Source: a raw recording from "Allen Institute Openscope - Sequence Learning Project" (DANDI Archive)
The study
Head-fixed mice on a running wheel passively watch three 2 s natural movie clips (A, B, C) while two-photon microscopy images four visual cortical areas at two depths. It asks whether neurons come to predict a learned sequence, and whether this is common to several areas.

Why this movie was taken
One of many recordings, not chosen for its content. Awake male mouse 703100 (135 days, Cux2-CreERT2;Camk2a-tTA;Ai93 GCaMP6f), lateromedial visual cortex (LM), 172 µm deep, 67 min into its first recorded A-B-C training session, in the random-order block after 500 A-B-C repeats. GCaMP6f in upper-layer excitatory neurons brightens when a cell fires. Left: fluorescence, fixed contrast. Right: dF/F against each pixel's median in this clip, 0 to +104%, extra smoothing; steady brightness is therefore removed. Flickering speckle is noise. 161 frames, about 0.37 s apart (4 raw frames averaged), 0-59.58 s; 1.2 µm pixels. Onsets (s): A 0.8, 4.8, 10.8, 16.8, 22.8, 24.8, 42.8, 48.9, 52.9, 54.9, 58.9; B 14.8, 20.8, 34.8, 38.8, 44.8, 50.9, 56.9; C -1.2, 2.8, 12.8, 18.8, 26.8, 32.8, 36.8, 46.8; grey 6.8, 8.8, 28.8, 30.8, 40.8. Running throughout, 3 s means 12-27 cm/s. Motion-corrected by the authors; bleaching uncorrected.

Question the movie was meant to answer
Which cells change brightness, when, and does this relate to clip, grey screen or running?

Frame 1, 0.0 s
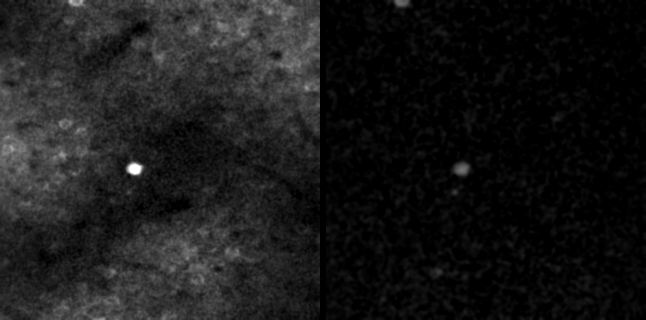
These are upper-layer excitatory neurons of the lateromedial area, a higher visual area driven largely by primary visual cortex and also receiving thalamic and feedback input. Spikes open voltage-gated calcium channels, and calcium entering the cell brightens GCaMP6f quickly, then the signal decays over several hundred milliseconds, so each frame reports recent firing rather than single spikes. Several somata appear as rings because the sensor is normally kept out of the nucleus; the haze between them is neuropil, dendrites and axons too fine to resolve, and the dark bands are probably blood vessels absorbing light. The random order tests whether cells follow clip content, grey screen or running, now that 500 A-B-C repeats could have built expectations.

Clip C has been on for 1.2 s, and activity is sparse, as is usual in layer 2/3. One central neuron is moderately above its own median, as is a cell cut by the top edge; a small spot beside the central neuron, perhaps one of its processes, is faintly raised. The central cell is also filled across its nucleus, which suggests heavy sensor expression or sustained high calcium, so its brightness alone is not proof of firing. Most other somata sit near baseline. One frame cannot tie either cell to clip C or running.

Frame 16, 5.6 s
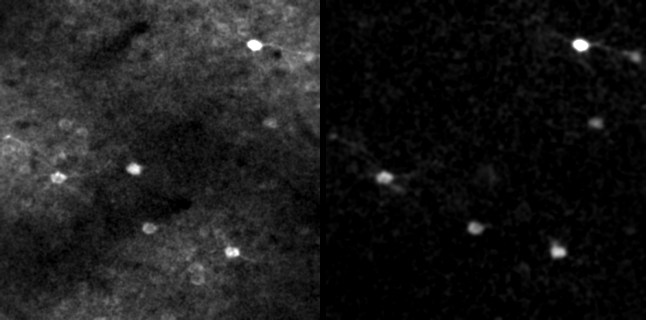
Small groups of neurons fire in turn, and two cells mark different moments of clip A. A lower-right soma is already bright with its dendrite lit 0.3 s into the first A, and an upper-right soma follows at 0.7 s; both are weak or near baseline through most of the following C, then fire in the same order 0.4 and 0.8 s into the next A. That repeated order suggests that each responds to its own moment in A, although two presentations are few. Running is continuous, so it does not obviously explain this alternation, but speed changes could contribute. Two further somata, left and below the central cell, are strong only at the second A, so responses vary between trials.

Around the most active cells, thin dendrites also brighten, probably from back-propagating spikes. Two lower-left neighbours brighten as each C ends, whereas a third flashes strongly late in the first C only; a lower soma fires 0.6 s into the second C. The central cell fades to its median over about 2.6 s yet remains bright and filled, supporting a high resting signal.

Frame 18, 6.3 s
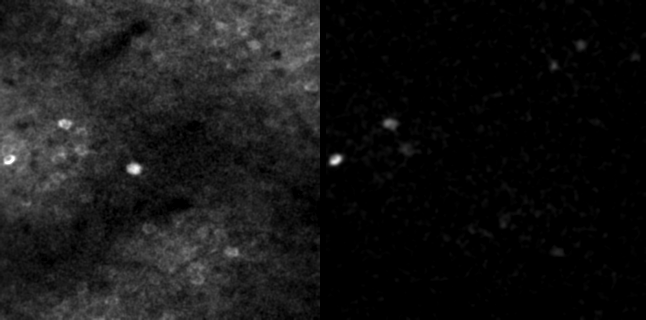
Activity passes from one small group of neurons to another while clip A is still playing. The cells active in the first 0.8 s of A have stopped firing, or nearly so: the upper-right soma falls to about half its signal in one frame and is faint by 6.3 s, and the left, lower-central and lower-right cells fade alongside it. That is about the pace at which GCaMP6f releases calcium as pumps and buffers clear it. The upper-right cell's dendrite is lost first, perhaps because thin processes clear calcium faster, though its weaker signal also reaches the noise sooner.

Meanwhile an upper-left neuron begins to rise at 6.0 s, and one at the left edge goes from baseline to strongly active by 6.3 s, its cytoplasm bright around a dark nucleus, so it probably fired a short burst. Cells rising while others fall argues against a shared running or arousal signal and fits different neurons preferring different moments of A. The first A ended in the same way, with both of these cells weakly raised 1.4-1.8 s in, so the order has already repeated once, with a larger left-edge response this time.

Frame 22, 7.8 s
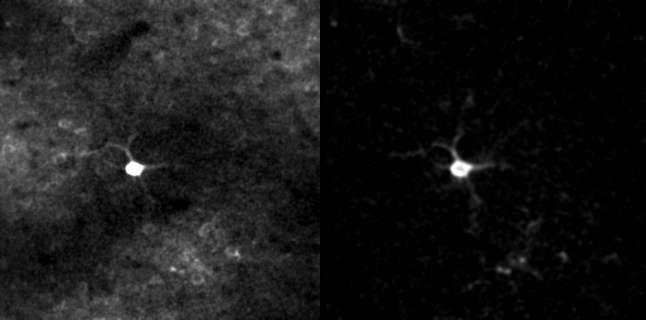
With clip A replaced by grey at 6.8 s, firing continues but in other neurons. The left-edge cell outlasts the upper-left one and is back to baseline by 7.1 s. A soma right of centre then flares and fades over the next two frames, which could be a response to the end of A or to grey onset.

About 1 s into grey, the central neuron goes from its median to the strongest signal so far within one frame, and its dendrites light up in several directions. This probably reflects a high-frequency burst, with back-propagating spikes opening dendritic calcium channels. Its large rise shows that its sensor was not saturated at rest. The nucleus brightens proportionally less than the cytoplasm, perhaps because calcium enters it later.

Lower-right puncta and thin processes also brighten from 7.4 s, probably belonging to cells mostly outside this plane. Most somata stay quiet, so a general running signal is unlikely; the central burst may be spontaneous, and later grey periods can test that.

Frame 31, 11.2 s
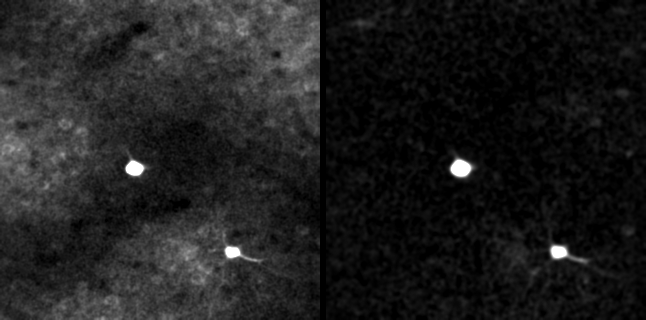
The central neuron bursts twice during the grey period, then a second neuron joins as clip A returns. The central cell's dendrites peak at 8.2 s, fade to about a fifth by 8.9 s, are just as bright again at 9.3 s and have almost gone by 10.8 s, while its soma stays strongly bright. Two bouts of firing about 1.1 s apart probably occurred, with thin dendrites clearing calcium quickly and the soma summing it. No image changed at either bout, so this looks internally driven; a delayed after-effect of A or a change in running speed remains possible.

A lower-right neuron goes from near baseline at 10.4 s to intensely active 0.4 s into A, with a dendrite lit, as early in both previous As, suggesting a burst driven by A's opening. The neuropil brightens widely in the same frame, so A's onset probably also excites many unresolved axons and dendrites. The upper-right A-responsive cell is still quiet, though its usual moment has not arrived.

The lower-right puncta reappear in the same pattern at 10.4 s while the rest of the field shows no matching change, which favours repeated firing in processes of an out-of-plane cell over brain movement.

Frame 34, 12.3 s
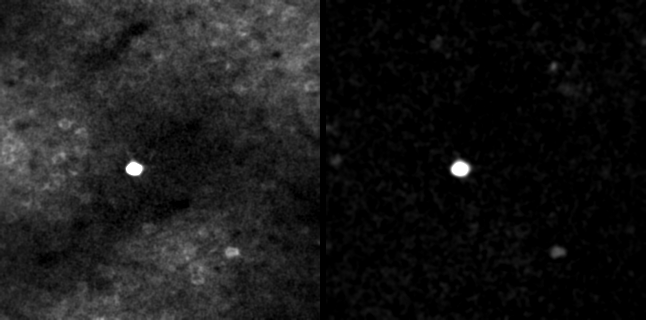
A brief volley 0.7 s into clip A supports some neurons preferring that moment. At 11.5 s two upper-right somata brighten together, one with a dendrite lit; a right-edge soma strengthens and a process at the left edge glows. All are much weaker by 11.9 s and nearly gone by 12.3 s, so each cell probably fired one short burst. This is the third A with upper-right activity near this phase, and the preceding grey lacked it, which favours the clip over steady running.

The later part repeats less well: the left-edge cell, strongly active 1.5 s into the previous A, is now barely raised. Different preceding images, fluctuating excitability or eye position could explain that.

The lower-right neuron starts losing its dendritic signal by 11.5 s and its soma is faint by 12.3 s, consistent with firing having stopped. The central soma stays strongly bright about 4 s after its first burst, with dendrites nearly dark, so calcium may be clearing slowly there or sparse firing continues.

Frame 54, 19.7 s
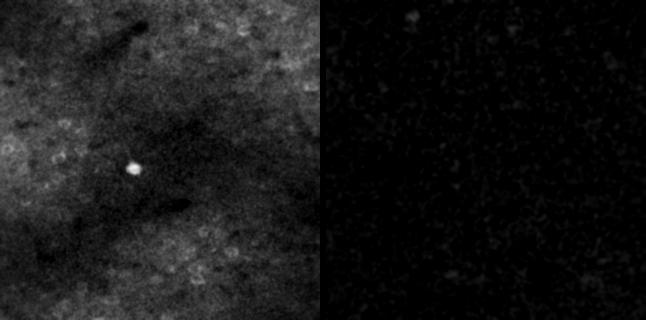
Clip A again recruits an onset cell and then a mid-clip group. The lower-right neuron, near baseline through B, is strongly active with its dendrite lit at 17.1 s, 0.3 s into A, as it was early in the three previous As. The images before A differed (C, grey, now B), which favours A itself over the transition. At 17.5 s, 0.7 s in, a right-hand soma becomes the brightest in the field and the upper-right cell joins more weakly. Late in this A, at 18.6 s, the left-edge cell is weakly raised again, so its late-A response may be real but variable.

Other clips recruit other neurons. A lower soma fires 0.6 s into C (13.4 s), does so again in the next C (19.4 s) and has nearly cleared by 19.7 s. In B another lower soma is intense 0.5 s in and an upper-right cell with bright dendrites 1.2 s in. Cells left of and below the central neuron light up at 14.5-14.9 s as C ends; the lower-left pair also did so when C gave way to A, so late-C content probably drives that pair.

The central soma sinks to its median by 18.6 s with a time constant near 2 s, whereas most transients here decay in 0.3-0.5 s. Abundant sensor probably buffers its calcium, though tapering firing could also contribute.

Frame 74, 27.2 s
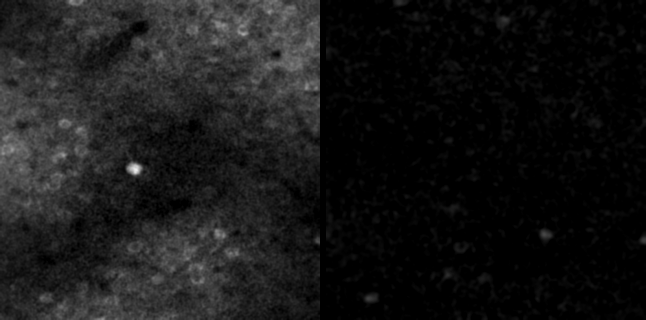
Clip A plays twice without a gap and drives much the same mid-clip group both times, the clearest support so far for tuning to clip content. About 0.7 s into the first A, at 23.5 s, two upper-right somata, a right-hand neuron and a left pair fire together; dendrites around the left pair light up, as expected from back-propagating spikes. Late in that A, at 24.6 s, the right-hand cell is back near baseline and a different left neuron is active. In the second A the upper-right, right-hand and left cells fire again at 25.3-25.7 s, mostly at least as strongly, so the immediate repeat brings little sign of adaptation. By 1.3 s in, most have cleared and the right-hand cell is still decaying.

During the preceding B, a neuron near the top edge and a lower one fire 0.4 s in. A lower-right soma flashes just as the second A ends, as a weaker response did at the end of the first A of the recording, and another set is active 0.4 s into the next C. The lower-right A-onset cell is silent throughout the first of these As and moderately active 0.5 s into the second, so its response can fail. The central neuron stays near its median despite continuous running, so running alone does not drive its bursts.

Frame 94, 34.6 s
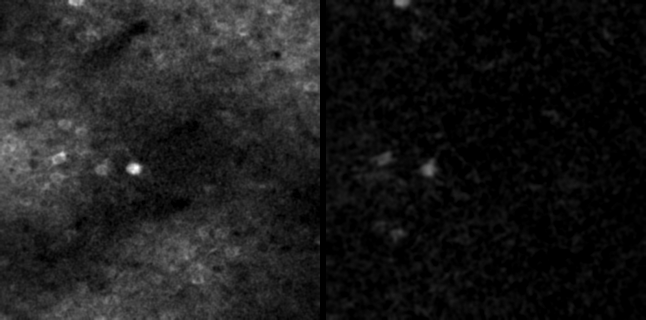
Clip C appears to engage a top-edge neuron in particular. It is raised through much of this C from 0.8 s in, at baseline in both grey periods, then raised again in the next C and strongest 1.8 s in. It was also active in the first two Cs, though hardly in the two after them, and in no A, B or grey so far. This favours C over continuous running. The early-C group at 27.2 s clears within about a second.

Grey does not silence the area. A soma right of centre fires 0.2 s after C gives way to grey, as it did 0.3 s after A gave way to grey, but not when grey follows grey, so a clip's end or grey onset probably drives it. A lower soma peaks 0.6 s into this grey, and a lower-right neuron fires strongly 1.2 s into the second grey. The central neuron stays at its median throughout, so its earlier burst was not a reliable grey response and was more probably internally driven.

Just before C gives way to B, a soma beside the central neuron and another farther left brighten, with fainter cells below. The first also fired late in C before B at 14.5 s and weakly before grey at 28.7 s, so late-C content explains it better than expectation of B. The neuropil is also slightly raised across the field, suggesting broader input, although slight axial motion is not excluded.

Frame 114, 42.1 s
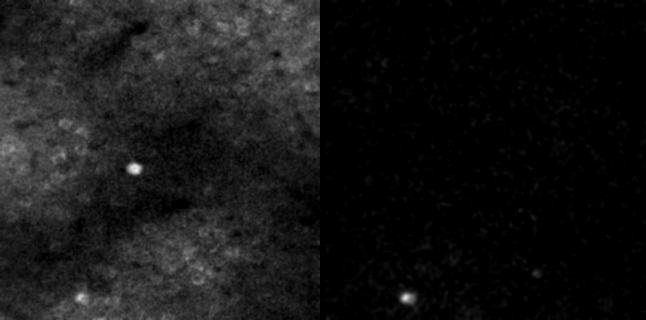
Three neurons now follow clip identity across an alternating C-B-C-B run. The top-edge cell, strong late in the first C, is at baseline 0.9 s into B, raised again 0.4 s into the next C and strong at 1.6 s, then gone in B and grey. A lower-left soma does the opposite, peaking 0.6-0.7 s into both Bs, as it did slightly later in both earlier Bs, and staying quiet in C and grey. A second soma right of centre fires 1.7-1.8 s into both Bs (36.5 and 40.6 s), whether C or grey follows, so late-B content probably drives it. Because the mouse runs throughout, the alternation points to visual drive, although speed could still modulate it.

Trials still differ. A lower soma that was intense 0.5 s into an earlier B is intense again in the first of these Bs and silent in the second, and two other lower somata flash late in the first B only. Another lower soma fires strongly 0.4 s into C and has cleared 1.2 s later, probably a brief burst.

The cells left of the central neuron rejoin at 38.7 s, 1.9 s into C, which supports late-C drive. In grey, a different lower-left neuron fires strongly at 1.3 s, perhaps spontaneously.

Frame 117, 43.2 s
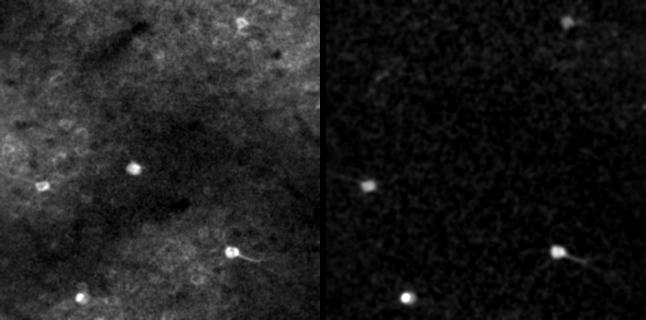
Clip A's return recruits three neurons within about 0.4 s. The strongest is the lower-right neuron seen at earlier A onsets: it is barely above background at 42.8 s, then strongly active with its dendrite lit at 43.2 s, probably a short burst with spikes back-propagating. It has now fired early in six of seven As, after grey, B, C or another A, missing only the one at 22.8 s, so it probably responds to A's opening images rather than to one transition.

A left soma, with a faint process, and an upper-right soma brighten in the same frame. The upper-right one also fired 0.3-0.7 s into both As of the back-to-back pair, slightly ahead of its mid-A neighbour. The neuropil rises across the field as well, so A's onset probably brings broad input on top of this sparse volley, which fits visual drive better than steady running.

The lower-left neuron active in grey stays bright throughout and strengthens by about a third at 43.2 s, so it probably keeps firing, and I can no longer read it as grey-specific. The central neuron remains near its median.

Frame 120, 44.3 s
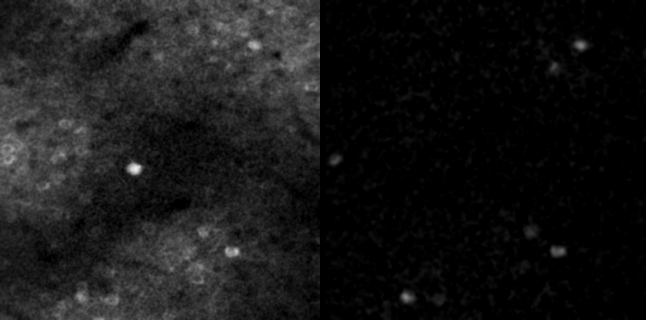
Clip A's mid-clip moment again recruits the upper-right neuron, which goes from barely raised to the strongest response in the field by 43.6 s, 0.8 s into A. Dendrites light up on both sides of its soma, so it probably fired a burst with back-propagating spikes. They are dark by 43.9 s while the soma is still at the display ceiling, which hides its early decay; it then falls steeply by 44.3 s, consistent with firing having stopped. The upper-right neighbour that led at 43.2 s has already faded, so it again runs slightly ahead of this cell, as in the back-to-back As.

A left-edge process glows at 43.6 s, as it has in the middle of every A so far, and the left-edge soma is weakly raised 1.5 s into A, adding modest support for its variable late-A response.

The early group subsides: the left cell drops to about a quarter within a frame, while the lower-right neuron fades more slowly after its dendrite dims. The lower-left neuron also declines, ending the activity it carried over from grey.

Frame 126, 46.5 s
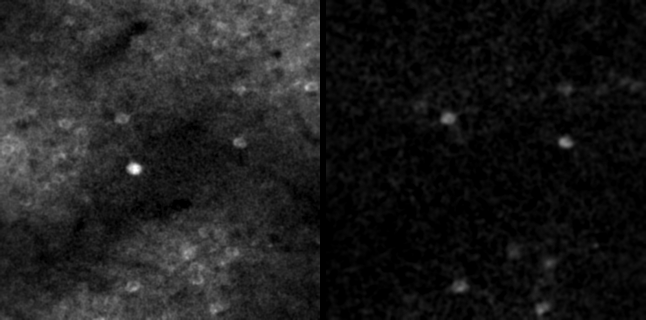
Clip B's arrival at 44.8 s brings in its own sequence of neurons as the clip A cells fall silent. A lower neuron jumps from baseline to intensely active by 45.1 s, 0.3 s into B, with faint neurites around it, and is still strong at 45.4 s before calcium clears by 46.5 s. It fired in the same way early in the Bs at 14.8 and 34.8 s but not in those at 20.8 and 38.8 s, so B drives it powerfully but not every time. An upper-central soma joins weakly for the same two frames.

A right-edge neuron rises at 45.4 s, peaks at 45.8 s and fades sharply by 46.5 s. It was also moderately active 0.5 s into the B at 14.8 s and quiet in the As, so it may prefer B, on few trials.

At 46.5 s, still before C, somata above the central neuron, to its right and in the lower field brighten together. The right-hand one fired at this phase of three earlier Bs, which were followed by A, C and grey, so late-B content explains it better than expectation of C. The background also rises evenly across the field, probably shared neuropil input, though slight tissue movement may contribute. The central neuron stays near its median.

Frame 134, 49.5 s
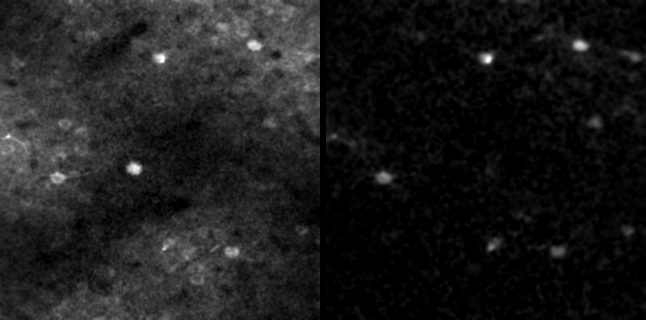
Clip A's return after C again recruits the lower-right neuron. At 49.2 s, 0.3 s into A, it is strongly active with its dendrite lit; by 49.5 s the dendrite has lost about four-fifths of its signal and the soma about two-fifths, consistent with a brief burst. It has fired early in A after grey, B, C and another A, so A's opening images probably drive it without needing the trained C-to-A order. The neuropil rises across the field in the same frame, as at several earlier A onsets.

A second wave follows at 49.5 s: upper-right and upper-central neurons fire strongly, a left soma lights with its processes, and a left-edge process glows as in earlier mid-A volleys.

During C, the late-B group largely fades within a frame. A near-top neuron peaks 0.9 s in, as in most earlier Cs, but the top-edge neuron is only weakly raised, so its C response looks less reliable. Just before A, at 48.8 s, several upper-left and lower-left cells fire together. Some of them also fired late in Cs that led to B or grey, so late-C content explains this better than expectation of A. The central neuron stays near its median.

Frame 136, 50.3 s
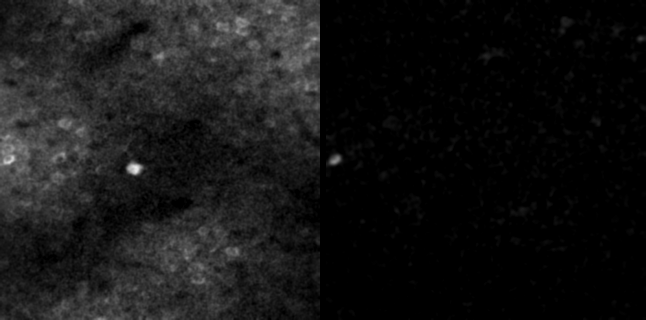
Clip A's activity passes from its mid-clip group to a single late neuron. The upper-right, upper-central and left somata dim at 49.9 s, while two adjacent somata above and to the right of the central neuron appear weakly. By 50.3 s all of these are near baseline, and the lower-right A-onset cell has cleared too, consistent with brief firing followed by calcium removal. Background dF/F also falls, as it does late in other As, so the shared input that follows A's onset has probably ended.

At 50.3 s, 1.4 s into A, the left-edge neuron goes from baseline to clearly active within one frame, its cytoplasm bright around a dark nucleus. It was strong at this phase of the A at 4.8 s and weakly raised late in most other As, which strengthens the case for late-A tuning with variable size from trial to trial. The nearby process was lit earlier and has now faded, so it probably belongs to another cell. Continuous running does not readily explain such staggered, phase-matched firing.

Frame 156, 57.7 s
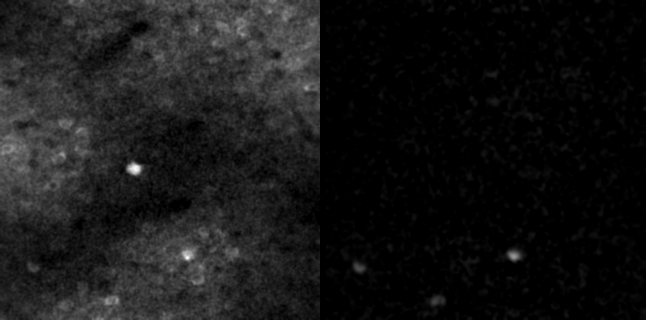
The lower-right neuron is not wholly exclusive to clip A, but A remains its main drive. It fires with its dendrite lit 0.5 s into B (51.4 s), the only B so far in which it does; it is weak 0.3 s into the first of two back-to-back As, then active with its dendrite lit from 0.2 s into the second. It stays silent through the first 0.8 s of the last B, so clip onset alone does not drive it. A feature weakly shared by both clips, or spontaneous firing, could explain the one exception.

The left-edge neuron reaches its strongest response at 50.6 s, 1.7 s into A, and decays into B. A right-hand neuron is intensely active 0.7 s into both As of the pair and nearly quiet between them at 55.1 s. The same cell fired in both halves of the earlier A-A pair, which supports mid-A drive with little adaptation to an immediate repeat.

At 57.3 s, 0.4 s into B, the lower B neuron is intensely active again, and the lower-left neuron joins, strongest at 57.7 s. That lower-left cell has now been active near this phase of every B, though sometimes weakly. The central neuron stays near its median despite continuous running.

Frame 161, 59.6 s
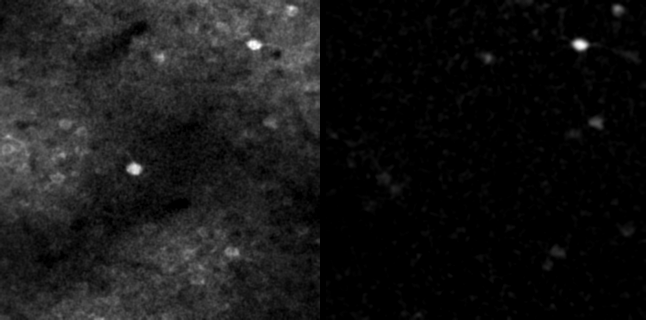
Clips B and A each recruit their own neurons, A's more reliably. At 58.1 s, 1.2 s into B, an upper-right neuron goes from baseline to an intense response with dendrites lit all around it, probably a burst with back-propagating spikes. Its dendrites are dark by 58.5 s and its soma nearly clear by 58.8 s. The same cell fired this way at the same phase of the B at 14.8 s but was faint or silent in the five Bs between, so a mid-B feature can drive it but seldom does, perhaps depending on gaze or excitability.

When A follows, the lower-right neuron brightens with a process faintly lit at 59.2 s, 0.3 s in. By 59.6 s it is fading, while the mid-A upper-right neuron fires strongly with its dendrite lit, joined weakly by upper-central, right-hand and left somata. That upper-right cell has now responded in the middle of all eleven As, though weakly in some, which makes A's early-then-middle order the best-supported pattern here.

Such staggered firing favours clip content over continuous running, though speed could still modulate it. The central neuron stays near its median, leaving its earlier bursts unexplained by clip, grey or steady running.

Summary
Excitatory neurons in upper-layer LM fired sparsely, and a few at a time took turns as the clips played. Calcium rose within a frame or two and usually decayed with a time constant of 0.3-0.5 s, so most events look like short bursts. In clip A, a lower-right neuron fired early (clearly in nine of eleven As), an upper-right neuron about 0.6-0.9 s in (all eleven, some weakly), and a left-edge neuron late (strong at 6.3 and 50.6 s). In B, a lower-left cell was active in all seven presentations, a lower cell strongly in four, and another right of centre late in most. In C, near-top and left-edge cells led, and lower-left cells fired as C ended. The strongest bursts often lit dendrites, probably through back-propagating spikes. Grey did not silence the area. The central neuron was the exception: two bouts in grey (7.8 and 9.3 s) left it elevated until 18.6 s.

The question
The movie answers this largely for clips. Of 111 active spots, 35 differed among A, B, C and grey more than shuffled labels allow (p < 0.01; about one expected by chance). Neuropil also rose a few per cent at many A onsets. The lower-right neuron prefers A but fired early in one B (51.4 s). Absent responses need not mean silence, because most one- and two-spike events escape detection in population imaging (PMC8060029). One soma right of centre fired only after A-to-grey and C-to-grey changes (7.1, 29.0 s), not B-to-grey, so a clip-end or grey-onset response is possible. Neither summed cell activity nor neuropil followed running speed in 3 s means; faster effects are untested. A lower-left cell fired at the end of every C, and another cell late in most Bs, whatever came next, so these look like clip responses rather than predictions. Learning cannot be judged without a pre-training comparison.

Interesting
The central neuron has sensor across its nucleus, high resting brightness and a decay near 2 s, about five times slower than most transients here. It may be overloaded with sensor that buffers calcium, may be unhealthy, or may fire persistently. In other work, nucleus-filled GCaMP neurons show abnormal calcium activity (PMC9699699). I am confident of the slow decay, not its cause. Cell-attached recording and repeated imaging over days would separate these.

Dendrites often darken before their somata. At 49.2-49.5 s, with the soma below the display ceiling, the dendrite kept about a fifth of its signal and the soma three-fifths. High surface-to-volume ratio could speed clearance, but dim signals also reach noise sooner. The mechanism is only moderately supported. Faster, unclipped imaging with fitted decay constants would test it.

Some cells respond almost all-or-none to the same images: the lower B neuron reached about 100% in four Bs and at most 3% in three, and an upper-right cell fired strongly in two of seven. Eye position, arousal or recent visual history might gate them. The variation is secure, the cause unknown. Many repeats with pupil, gaze and speed as regressors would show which matters.

